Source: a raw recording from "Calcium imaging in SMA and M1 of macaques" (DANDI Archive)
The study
The authors image calcium in projection neurons in deep layers of the supplementary motor area (SMA) or primary motor cortex (M1) of rhesus macaques, at rest or during an arm-reaching task. They compare activity between conditions and test for synchrony and sequential patterns.

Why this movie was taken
It is one of many recordings in the collection, here SMA of an awake 4-year-old male (monkey U) at rest, with no task or stimulus. GCaMP6f, delivered by AAV mainly to projection neurons, brightens as calcium rises with firing. A head-mounted one-photon miniscope images through an implanted gradient-index lens. Left: raw fluorescence, mostly out-of-focus glow. Right: same field, local dF/F above each pixel's 25th percentile in this clip, diffuse background removed, black 0 to white +1.8% (asinh scale). Active neurons would be bright spots; fine speckle is noise; tissue movement can outline vessels or steady spots. The clip runs 0 to 29.8 s, 150 frames 0.2 s apart, each averaging two raw frames (10 Hz); pixels binned 4x4. The excerpt was placed around a randomly chosen event in the authors' table; its cell and time are not given. Motion and bleaching are uncorrected. The scale is not recorded; the view may be rotated or mirrored.

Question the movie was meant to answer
Do any SMA neurons in this field change their calcium signal at rest, and if so where, when and together or separately?

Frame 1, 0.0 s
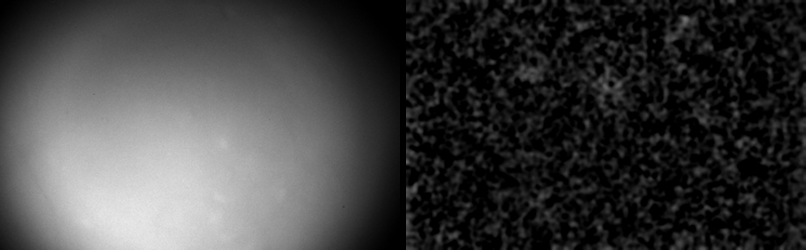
The deep-layer projection neurons of the supplementary motor area are nearly silent as the clip opens, with perhaps three exceptions. These pyramidal cells send SMA's output to motor cortex, striatum, brainstem and spinal cord, and SMA helps prepare and order self-generated movements. Each spike opens voltage-gated calcium channels; the calcium binds GCaMP6f, which brightens within about a tenth of a second and dims over several tenths or longer as pumps and buffers clear it. A bright spot therefore reports a recent spike or burst, though single spikes may be missed. With the monkey awake but given no task, the recording asks whether these cells fire spontaneously, and whether alone or together.

Most of the raw glow probably comes from out-of-focus somata and dendrites, and its few compact spots could be cells with high resting fluorescence, not necessarily active ones. In dF/F, three weak, soft patches rise just above the speckle: one central, one in the close-up, and a third farther away. Their breadth suggests somata blurred by scattering tissue. They may be the tails of calcium transients that began before the clip, but uncorrected bleaching or tissue movement could also lift them, so only their time course can tell.

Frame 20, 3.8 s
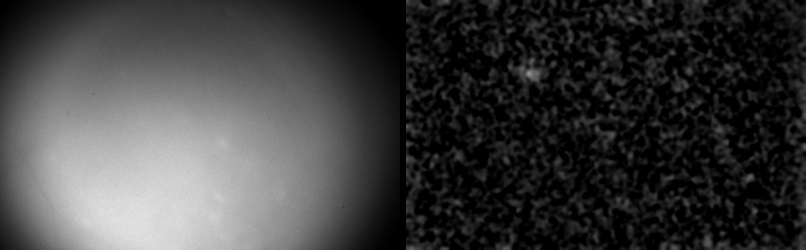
Two SMA neurons fire spontaneously as a third patch fades. The strongest cell, one of the three faint patches noted at the start, gains calcium from 0.4 s, peaks at about 1.4 to 2.0 s and has lost roughly a third of its signal by 3.8 s. For this cell the earlier "tail of a transient" reading was wrong, because its signal was still rising. GCaMP6f reports one short burst with a rise of about a tenth of a second, so a climb of about a second points to repeated spikes adding calcium faster than pumps clear it. The slow fall probably means firing tapers off, although strong indicator buffering could also prolong it.

The patch near the field's border dips after the opening, then flashes as a compact spot from 1.4 to 1.8 s and dies away by about 3.4 s, as expected of a cell's brief burst. It joins while the first cell is still climbing, about a second after that cell's start, so the two overlap without a shared onset. The central patch fades towards the speckle by 2 to 3 s, which fits a decaying transient but could also be a change in background. The raw cells stay in place throughout, so tissue movement does not explain either bright spot.

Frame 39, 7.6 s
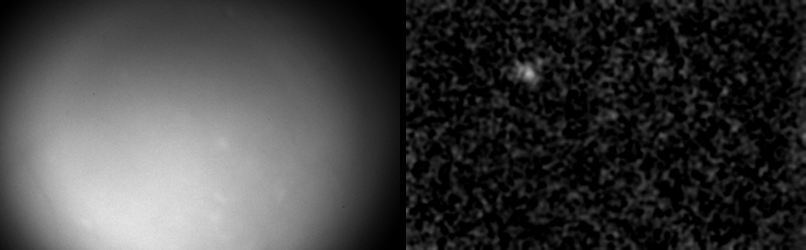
The same SMA neuron fires again rather than winding down, so the idea that its activity was simply tapering off by 3.8 s now looks too simple. Its calcium turns upward by about 4.4 s, reaches a second maximum near 5.4 s, sinks almost to the 3.8 s level at 6.8 to 7.2 s, and is rising again at 7.6 s. These waves are slower and larger than the frame-to-frame flicker, so the cell probably fires in successive bouts, each adding calcium before the last has been cleared. Individual spikes cannot be resolved. Some deep-layer pyramidal cells do fire tonically at rest, but the frames cannot say whether recurrent input or an unrecorded small movement by the monkey drives this one.

Slow tissue drift is an unlikely cause, since the raw cells hold their places and no other soma-like spot changes with it. Those compact raw cells show no matching rise, so their resting brightness probably reflects indicator load rather than firing. Faint spots elsewhere at 4.4 s do not persist, leaving no evidence of synchrony.

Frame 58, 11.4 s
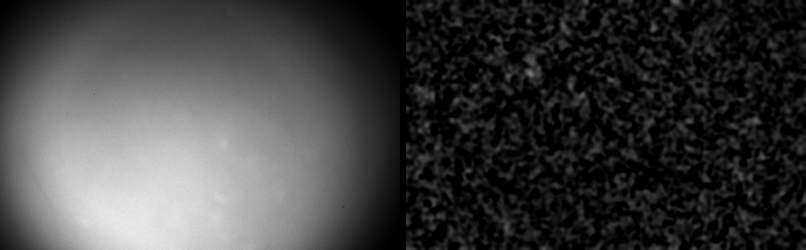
The active SMA neuron winds down over several seconds after one more bout, while a cell at the field's edge gives a small separate flash. The first cell's calcium peaks again near 8.2 s, stays high through 9.6 s and then declines with flicker, to about two thirds of that level by 10.2 to 11.2 s and less at 11.4 s. A fall this slow is gentler than GCaMP6f would show if every spike stopped at once, so firing probably thins out gradually, with sparse spikes still replacing part of the calcium that pumps remove. The cell may be losing excitatory drive, receiving inhibition, or adapting as calcium-activated potassium channels open; the frames cannot separate these. The raw cells do not shift, so movement is not the cause.

The edge spot appears at 8.8 s, holds at 9.0 s and is nearly gone by 9.4 s, consistent with a short run of spikes in a cell cut off by the border. It comes while the first cell is still high, so the first cell neither starts nor stops with it. The central patch's weak flicker at 7.6 s does not persist.

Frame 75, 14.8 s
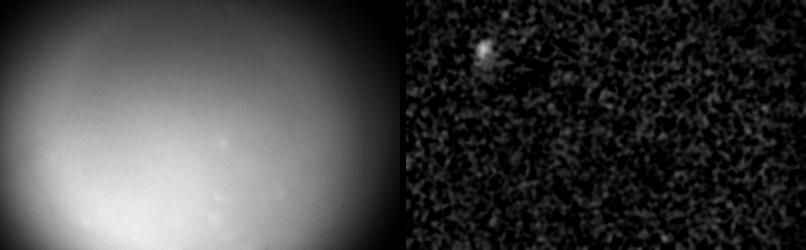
A second SMA neuron appears to fire a strong spontaneous burst while the first falls quiet. Its site is indistinguishable from speckle at 14.2 s, lifts broadly at 14.4 s and forms a bright, soma-sized spot at 14.8 s, well apart from the first cell. A rise within 0.6 s suits a rapid burst opening voltage-gated calcium channels, unlike the first cell's slower climb. The dim extension beside it could be a proximal dendrite, another cell or scattered light. The raw cells stay put, which argues against a tissue shift, and the decay will be informative.

The first cell's signal declines until about 13.2 s and then disappears, so any remaining firing has probably stopped or become too sparse to detect. Two weaker sources are active in between. One, beyond the field's centre, switches on by 11.8 s and fades over the next two seconds; the other, close to the first cell, appears at 12.2 s and still flickers above noise at 14.8 s. Both are faint but last far longer than the speckle, so they are probably out-of-focus or weakly firing cells. Their starts are about half a second apart, and neither begins with the strong burst.

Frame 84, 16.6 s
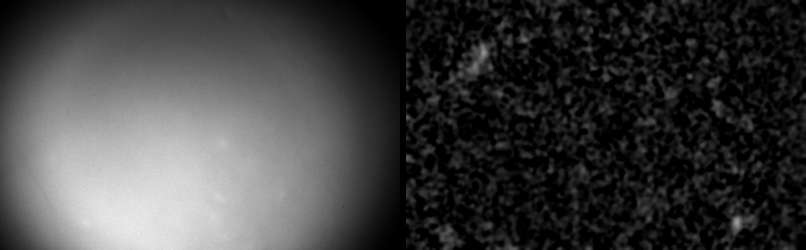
The second SMA neuron probably keeps spiking for over a second, then slackens as another projection neuron far across the field begins to fire. The second cell's spot stays bright from 14.8 to 16.0 s, then is dimmer at 16.2 to 16.6 s. GCaMP6f would have dimmed sooner after one brief burst, so my single-burst reading now looks too short; continued spikes probably replaced the cleared calcium. As that spot dims, an adjoining source on its outer side brightens at 16.4 to 16.6 s and draws the signal out lengthwise. Opposite changes in the two parts favour a neighbouring cell over a single soma with a dendrite.

The far cell is barely above noise through 15.8 s, faint at 16.0 s and compact and bright at 16.4 and 16.6 s. Its rise within about 0.8 s suggests a short run of spikes. It starts more than a second after the second cell, so this is not a synchronous onset, and one such succession could be chance rather than a sequence.

The raw cells neither shift nor soften, so movement does not explain the new shape. The diffuse glow swells by several percent to 15.4 s and subsides, which could be activity in many unresolved cells and their processes or a change in blood volume.

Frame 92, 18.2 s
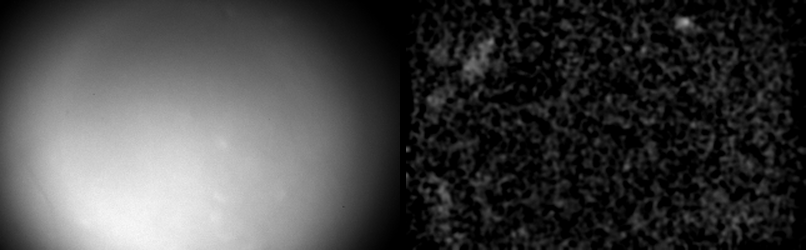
SMA activity shifts between scattered neurons: the far cell quiets, a source adjoining the second cell takes over that spot, and the border cell from the opening seconds fires again. The far cell's calcium stays high to 17.2 s, roughly halves by 17.6 s and leaves a weak remainder, a decay that fits spikes becoming sparse and pumps clearing calcium. At the elongated spot, the part that fired at 14.8 s goes on weakening slowly while the adjoining part climbs to a peak near 17.6 s. Two lobes with different time courses are probably two adjacent cells, so the renewed strength by 17.2 s comes mainly from the neighbour and the second cell was indeed slackening.

The border cell is near noise at 16.6 s, faint at 16.8 s, clear by 17.2 s and brightest at 17.8 s; it is still bright at 18.2 s. Its site is the one that flashed at 1.6 s, so one neuron probably fires in repeated bouts. A weak patch beside the second cell appears with it at 17.2 s, hinting at shared drive, but one coincidence cannot establish synchrony. The overall glow brightens at 18.2 s and the processed field gains a dark rim, while the raw cells stay in place, so this is a diffuse change rather than movement.

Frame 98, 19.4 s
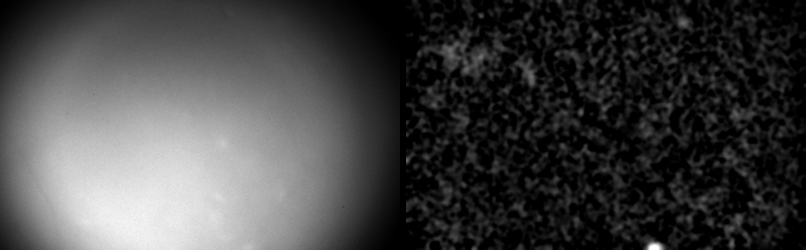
A projection neuron at the field's edge fires strongly, and the first cell begins to stir again at almost the same moment. The edge cell's calcium is near noise at 18.4 s, clear at 18.6 s and at its maximum by 19.0 to 19.2 s, where a small spot also emerges in the raw glow; it is the site that flashed briefly at 8.8 s. So steep a rise suggests a rapid burst. The bright spot to 19.4 s looks flat mainly because the display saturates there, so it is not by itself evidence of a sustained plateau. The raw cells stay put, which favours calcium over a soma moving into view.

The first cell, silent since about 13.6 s, lifts weakly above noise from 18.6 s and more clearly by 19.4 s. The two starts fall within about 0.2 s, but the first cell's is faint and the background is also brightening, so a common trigger is only possible.

The border cell dims by 18.6 s and leaves a weak remainder, as expected when spikes become sparse. The second cell's elongated signal declines while a broad patch lifts on its outer side, probably overlapping out-of-focus cells or dendrites.

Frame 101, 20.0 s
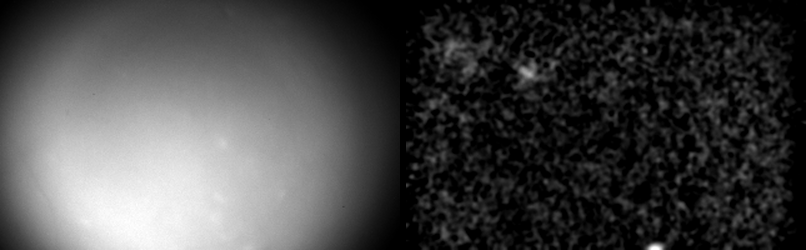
The first SMA neuron returns to strong firing as the edge neuron's calcium starts to decay. The spot that lifted weakly at 18.6 s sits where that neuron was active during the opening ten seconds; it is compact and soma-like by 19.6 s and brightens through 20.0 s. A graded climb over more than a second, much like its first bout, suggests several spikes adding calcium faster than pumps clear it. The overall glow brightens and the dark rim returns at 20.0 s, but the climb starts earlier, so that diffuse change cannot explain all of it.

The edge cell still looks bright, though its raw signal has fallen by about a third from its peak near 19.2 s. That points to a strong burst followed by thinning spikes and calcium clearance rather than a steady plateau, which the saturated display hides. The second cell's broad patch flickers without a clear trend. The edge cell's rise is steep and the first cell's is slow, so even with close starts they look coactive rather than locked together.

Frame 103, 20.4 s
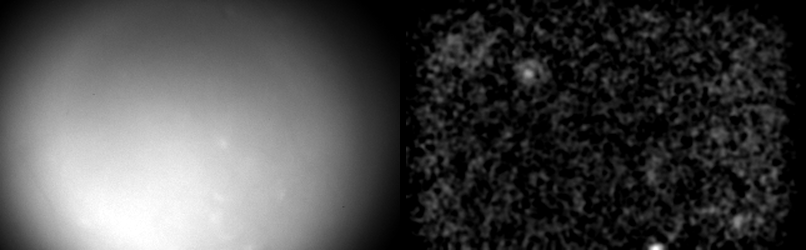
The far SMA neuron that fired at 16.6 s probably fires again, while the first cell stays strongly active and the edge cell fades. The far cell's spot is weak at 20.0 s, faint at 20.2 s and brighter and soma-sized at 20.4 s, at the same place as its earlier bout, so a few new spikes adding calcium are likelier than a new cell. It is still weak, and broader patches lift around it at 20.4 s, so diffuse background may contribute.

That background matters for the question of togetherness. The diffuse glow surges across the whole field by roughly a tenth to a maximum at 20.4 s, without any shift of the raw cells. It could be calcium in many out-of-focus cells and their processes, or a blood-volume change; the processed view removes it and cannot show which.

The first cell holds its calcium and now forms a compact core with a dim halo, probably a soma blurred by scattering tissue. The edge cell's visible cap shrinks, as its raw signal has fallen to about half its peak, which fits calcium clearance. Activity now overlaps across distant cells.

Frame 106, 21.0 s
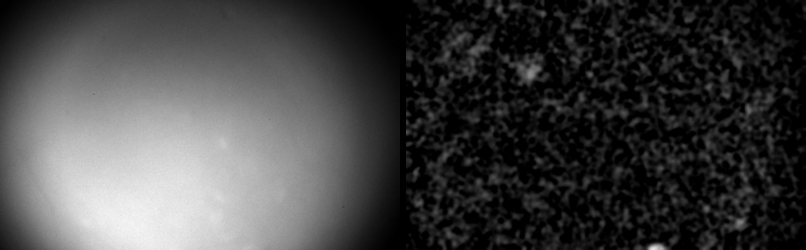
The first cell probably slackens its firing while the edge neuron's calcium goes on declining slowly. The first cell's compact core holds through 20.6 s, then breaks up at 20.8 s into a dimmer, broader patch that remains well above the speckle at 21.0 s. A modest loss over about 0.4 s fits fewer spikes and continued calcium clearance; the raw cells keep their size, so a focus shift is unlikely. The edge cell is still conspicuous but below half its peak, so it may add only occasional spikes while earlier calcium is cleared. The two cells therefore decline together in part, although the edge cell began to fall more than a second earlier.

The far cell persists weakly: its spot dips at 20.6 s and is still above noise at 20.8 and 21.0 s. That supports a small second bout there, though not a strong one. The broader patches around it fade as the overall glow subsides, so they follow the diffuse background rather than resolved cells.

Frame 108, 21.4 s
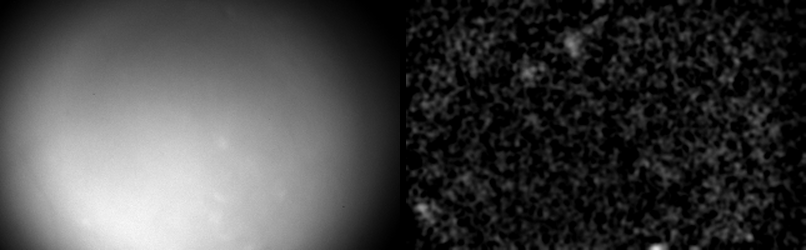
Two SMA projection neurons far apart may begin firing almost together, the closest coincidence so far. One lies just beyond the first cell, on the side away from the second; the other lies near the field's lateral edge. Neither stands out at 21.0 s, but both form soft, soma-sized spots at 21.2 s and persist at 21.4 s. A rise within 0.2 s fits a few spikes admitting calcium. Shared input could recruit both, but so could chance. The raw cells neither move nor change size consistently, so a focus shift is not a good explanation for two new spots.

The edge neuron remains visible at well under half its peak, consistent with slow calcium clearance and perhaps some continuing spikes. The first cell keeps a dim, uneven patch and weakens only slowly, suggesting sparse firing rather than a full stop. The second cell's diffuse patch breaks up by 21.4 s, consistent with winding down. The far cell is still present at 21.2 s and sinks towards noise at 21.4 s, so its second bout was short. Activity remains a changing, partly overlapping set, with no field-wide synchrony among resolved cells.

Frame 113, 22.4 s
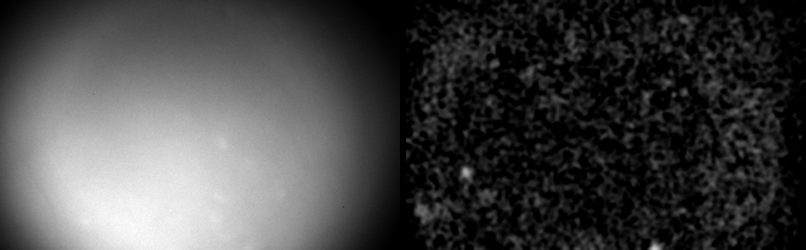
A compact SMA projection neuron, a short way inward from the lateral-edge cell, probably begins firing as the pair that seemed to start together declines. The compact cell's calcium lifts slightly from 21.4 s, is faint at 21.8 to 22.0 s, distinct at 22.2 s and brighter at 22.4 s. That slow climb suits several spikes adding calcium faster than it is cleared. The raw cells keep their size, so returning focus does not explain it.

Of the pair, the cell beyond the first cell fades from its 21.4 s maximum to a weak remainder, while the lateral-edge cell stays near its peak to 22.2 s and then dims. Their different durations weaken the case for shared drive, without excluding a common trigger. The first cell falls close to the speckle by about 22.0 s, so its firing has probably become too sparse to follow.

The edge neuron remains visible over three seconds after its burst, but at roughly a third of its peak, so its long signal is mostly slow decay, perhaps prolonged by further spikes. Broader patches opposite the new cell flicker without persisting.

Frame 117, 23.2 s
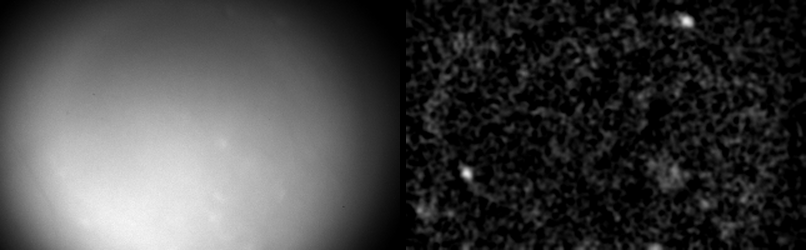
The opposite-border neuron fires its strongest bout so far, as the edge neuron's calcium continues a slow decline. This is the border site that flashed at 1.6 s and fired from 17.2 s, so the same cell has probably burst three times. Its calcium is weak at 22.4 to 22.6 s, a soft spot at 22.8 s, then compact and bright at 23.0 and 23.2 s. This graded climb suggests repeated spikes admitting calcium faster than pumps clear it. The edge neuron shows no sharp step here; it dims gradually towards a weak remainder, as expected of calcium being cleared after spikes become few. The two change in opposite directions, but one such succession does not show that one drives the other.

The compact cell inward from the lateral edge brightens further by 23.0 s and persists, strengthening the case for ongoing spikes. It now overlaps with the opposite-border cell after starting about a second earlier. The lateral-edge cell stays weak and flickering. A broad patch appears only at 23.2 s and could be out-of-focus activity or changing background.

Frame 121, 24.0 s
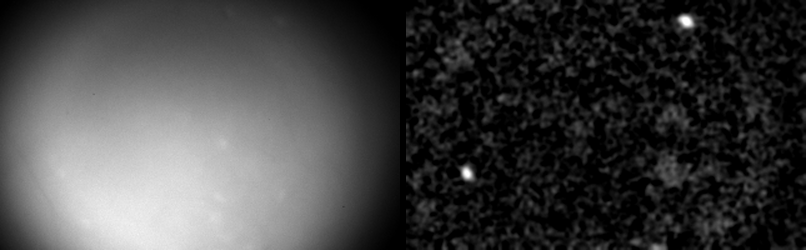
Two distant SMA projection neurons step up their activity while the rest of the field stays weak. The cell near the border opposite the edge neuron brightens most clearly by 23.6 s and holds. The compact cell inward from the lateral edge climbs more unevenly through 24.0 s. Faint raw spots now mark both, and both stay compact, so continued spikes adding calcium explain this better than movement. Their overlapping rises could reflect shared drive, but with staggered starts and different time courses they are coactive rather than clearly synchronous. Near-saturated display hides their peaks.

The lateral-edge cell sinks into speckle by about 23.6 s, probably because its firing has become too sparse to detect. The edge neuron keeps a weak remainder.

The broad patch I noted at 23.2 s persists through 24.0 s, so it is not a one-frame flicker. Its width suggests out-of-focus somata or dendrites, though slow background change remains possible. A fainter patch nearby from 23.6 s is too weak to assign.

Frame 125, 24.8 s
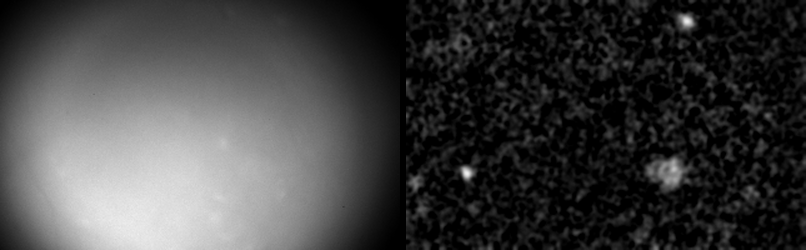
A deep source in SMA, probably one or more out-of-focus projection neurons, raises its calcium while the two compact cells ease off. The broad patch that was weak at 24.0 s brightens clearly by 24.4 s and gains a little more by 24.8 s, so the slow background change I allowed for now looks less likely. A rise over about 0.4 s followed by a high level suits repeated spikes. The patch is about twice as wide as either compact cell, with a main lobe and a weaker one on its inner side, so it could be two adjacent somata or a soma with dendrites, blurred by scattering. Its mottled interior shifts from frame to frame and is probably noise.

The opposite-border cell dims modestly by 24.8 s and the compact cell slightly, probably because firing slackens, since the raw cells do not soften. The edge neuron's remainder is close to the speckle. At 24.8 s a small spot lifts at the lateral margin, about three spot widths from the lateral-edge cell, so it is probably another neuron. The deep source's rise mostly precedes the compact cells' dimming, giving overlap rather than a clear handoff.

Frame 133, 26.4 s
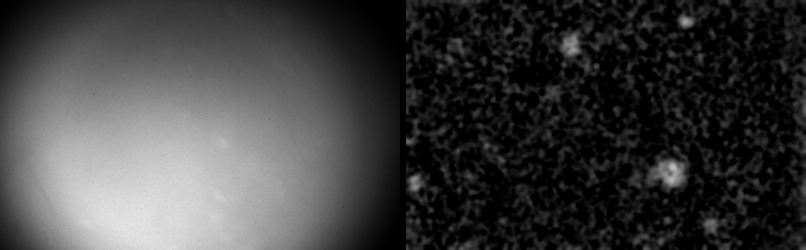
A neuron at the lateral margin fires as the compact cell winds down, and the cell beyond the first cell then starts a second bout. The marginal spot, faint at 24.8 s, is clear by 25.0 s, peaks near 25.6 s and is still present at 26.4 s. It lies about three spot widths from the lateral-edge cell that fired at 21.2 s, whose own site stays at noise, so this is probably a separate neuron rather than that cell resuming. The compact cell dims from 25.0 s and is nearly lost by 26.4 s, as expected if spikes stop and pumps clear the calcium. Both are visible together until about 25.8 s, so this is not one cell shifting position, but a single exchange cannot show inhibition.

The cell beyond the first cell is soft at 26.2 s and clearer and soma-sized at 26.4 s, at the site active from 21.2 s. It starts alone this time, without the lateral-edge cell, which weakens the idea that the two share a fixed drive. A weak spot beyond the broad patch at 26.4 s is too brief to call. The opposite-border cell fades gradually, probably through sparser firing.

The broad patch holds and its inner lobe weakens relative to the main one, making separate sources somewhat likelier.

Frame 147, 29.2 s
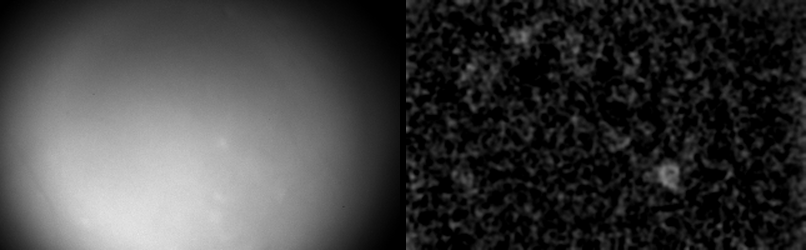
SMA's active set shrinks as three projection neurons fall quiet, while a patch close to the first cell's site switches on again and the long-active deep source finally weakens. The cell beyond the first cell peaks at about 26.6 s, dims by 27.4 s and leaves a weak remainder at 28.2 s, as expected if a short run of spikes ends and pumps clear the calcium. The marginal cell sinks towards speckle by 27.4 s, and the opposite-border cell by 28.2 s. Their staggered losses resemble separate reductions in firing more than shared inhibition, though slow withdrawal of common drive is possible.

The deep source loses much of its inner lobe while its main lobe stays bright until 28.8 s, strengthening the case for two sources. By 29.2 s the main lobe is dimmer, probably because spiking slackens. The patch near the first cell rises within about 0.4 s to a maximum at 28.6 s and persists at 29.2 s, at the place that was weakly active from about 12 s, so it is probably a neuron's second bout. The dark area beside it is the first cell's own site, whose fluorescence has sunk below its reference level; the raw cells do not move, so displacement is unlikely.

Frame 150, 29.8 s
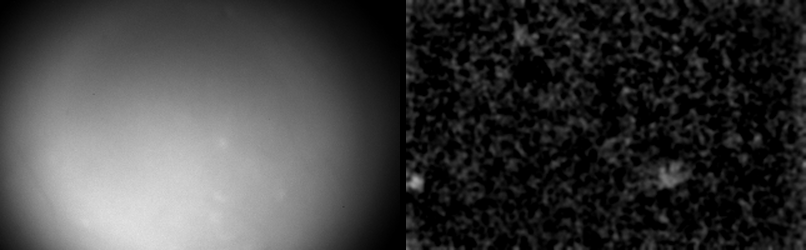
The neuron at the lateral margin probably fires again as the clip ends, while the deep source winds down unevenly. Its site, active from 24.8 to about 27 s, is close to speckle at 29.4 s, faint at 29.6 s and compact and bright at 29.8 s, a rise that suits a rapid burst. The raw cells stay put, which favours calcium over movement, but the decay is not recorded.

The deep source holds at 29.4 s, then becomes dimmer and irregular by 29.8 s, consistent with sparser spikes and calcium clearance. The patch near the first cell persists, so its second bout is not a flicker. The dark area beside it remains at the first cell's site and probably reflects that cell's lowered fluorescence.

Across the 30 s, a dozen or so scattered sources probably fire at rest, mostly for about one to several seconds each, and several fire more than once from the same place. Their bouts overlap but mostly start separately. A few near-coincident starts, around 17.2, 18.6 and 21.2 s, involve different cells each time and cannot establish synchrony, nor do single successions establish a sequence.

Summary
SMA's deep projection neurons fire in scattered, overlapping bouts while the monkey rests, and several fire more than once. Each spike admits calcium, which brightens GCaMP6f until pumps and buffers clear it. The first cell is active from 0.4 s in three waves, declines gradually from 9.6 to about 13.6 s, and fires again from 18.6 to about 22 s. The opposite-border cell bursts at 1.6 s, 17.2 s and, most strongly, 23.6 s. A second cell starts at 14.4 s, an adjoining one at about 16.4 s and a far cell at 16.0 s, with a weaker return at 20.4 s. An edge neuron flashes at 8.8 s and bursts at 18.6 s. A compact cell climbs from 21.4 to 24.0 s, and a broad, probably deep source is high from 24.4 s until about 29 s. A marginal cell fires at 24.8 and 29.8 s.

Comparing positions corrects the count: the spot at 20.0 s is the first cell, the "newcomer" at 20.4 s is the far cell, and the spot at 26.2 s is the cell of 21.2 s. The marginal cell is distinct from the lateral-edge cell.

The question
Yes: about twelve sites, scattered over the field, change their calcium at rest. The clearest are the first cell, the opposite-border cell, the edge neuron and the compact cell (see 24.0 s). The raw cells shift by less than about 0.2 pixels, so movement does not explain them. Most bouts start separately. Near-coincident starts occur around 17.2, 18.6 and 21.2 s, with different cells each time. Shifting the traces at random against each other gives slightly less clustering than observed (p about 0.04, sites picked by eye), too weak to claim synchrony. The diffuse glow, removed from dF/F, also rises by roughly a tenth to a peak at 20.4 s, so shared activity among unresolved cells is possible. Missed spikes are likely: in mouse cortex, typical population imaging often detects under 10% of single spikes (PMC8060029).

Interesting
1. Calcium rises in well under a second in most bursts but takes about one to two seconds to halve. The edge neuron's apparent three-second plateau is a saturated display: its raw signal peaks near 19.2 s and halves by about 20.4 s. The first cell's nine-second signal and the deep source (24.4 to 28.8 s) do suggest renewed or sustained spiking, of which I am moderately sure. Electrical recording with video and muscle activity would test the cause.

2. A small set of sites is reused: the first cell, the opposite-border cell, the marginal cell, the cell of 21.2 and 26.2 s, and a weaker patch near the first cell (12.2 and 28.6 s). I am fairly sure the places recur, less sure each is one cell. Longer sessions with identified cells would test whether the same few neurons dominate.

3. The first cell's site turns dark from about 26 s and at 29.8 s is about half a percent below its level in the quiet gap at 15 to 18 s. Tonic firing may have paused, but slow bleaching or background change could do this. The whole-field glow is equally ambiguous, because blood-volume changes contaminate widefield calcium signals (PMC12119086). A calcium-insensitive second label would separate these; confidence is low.

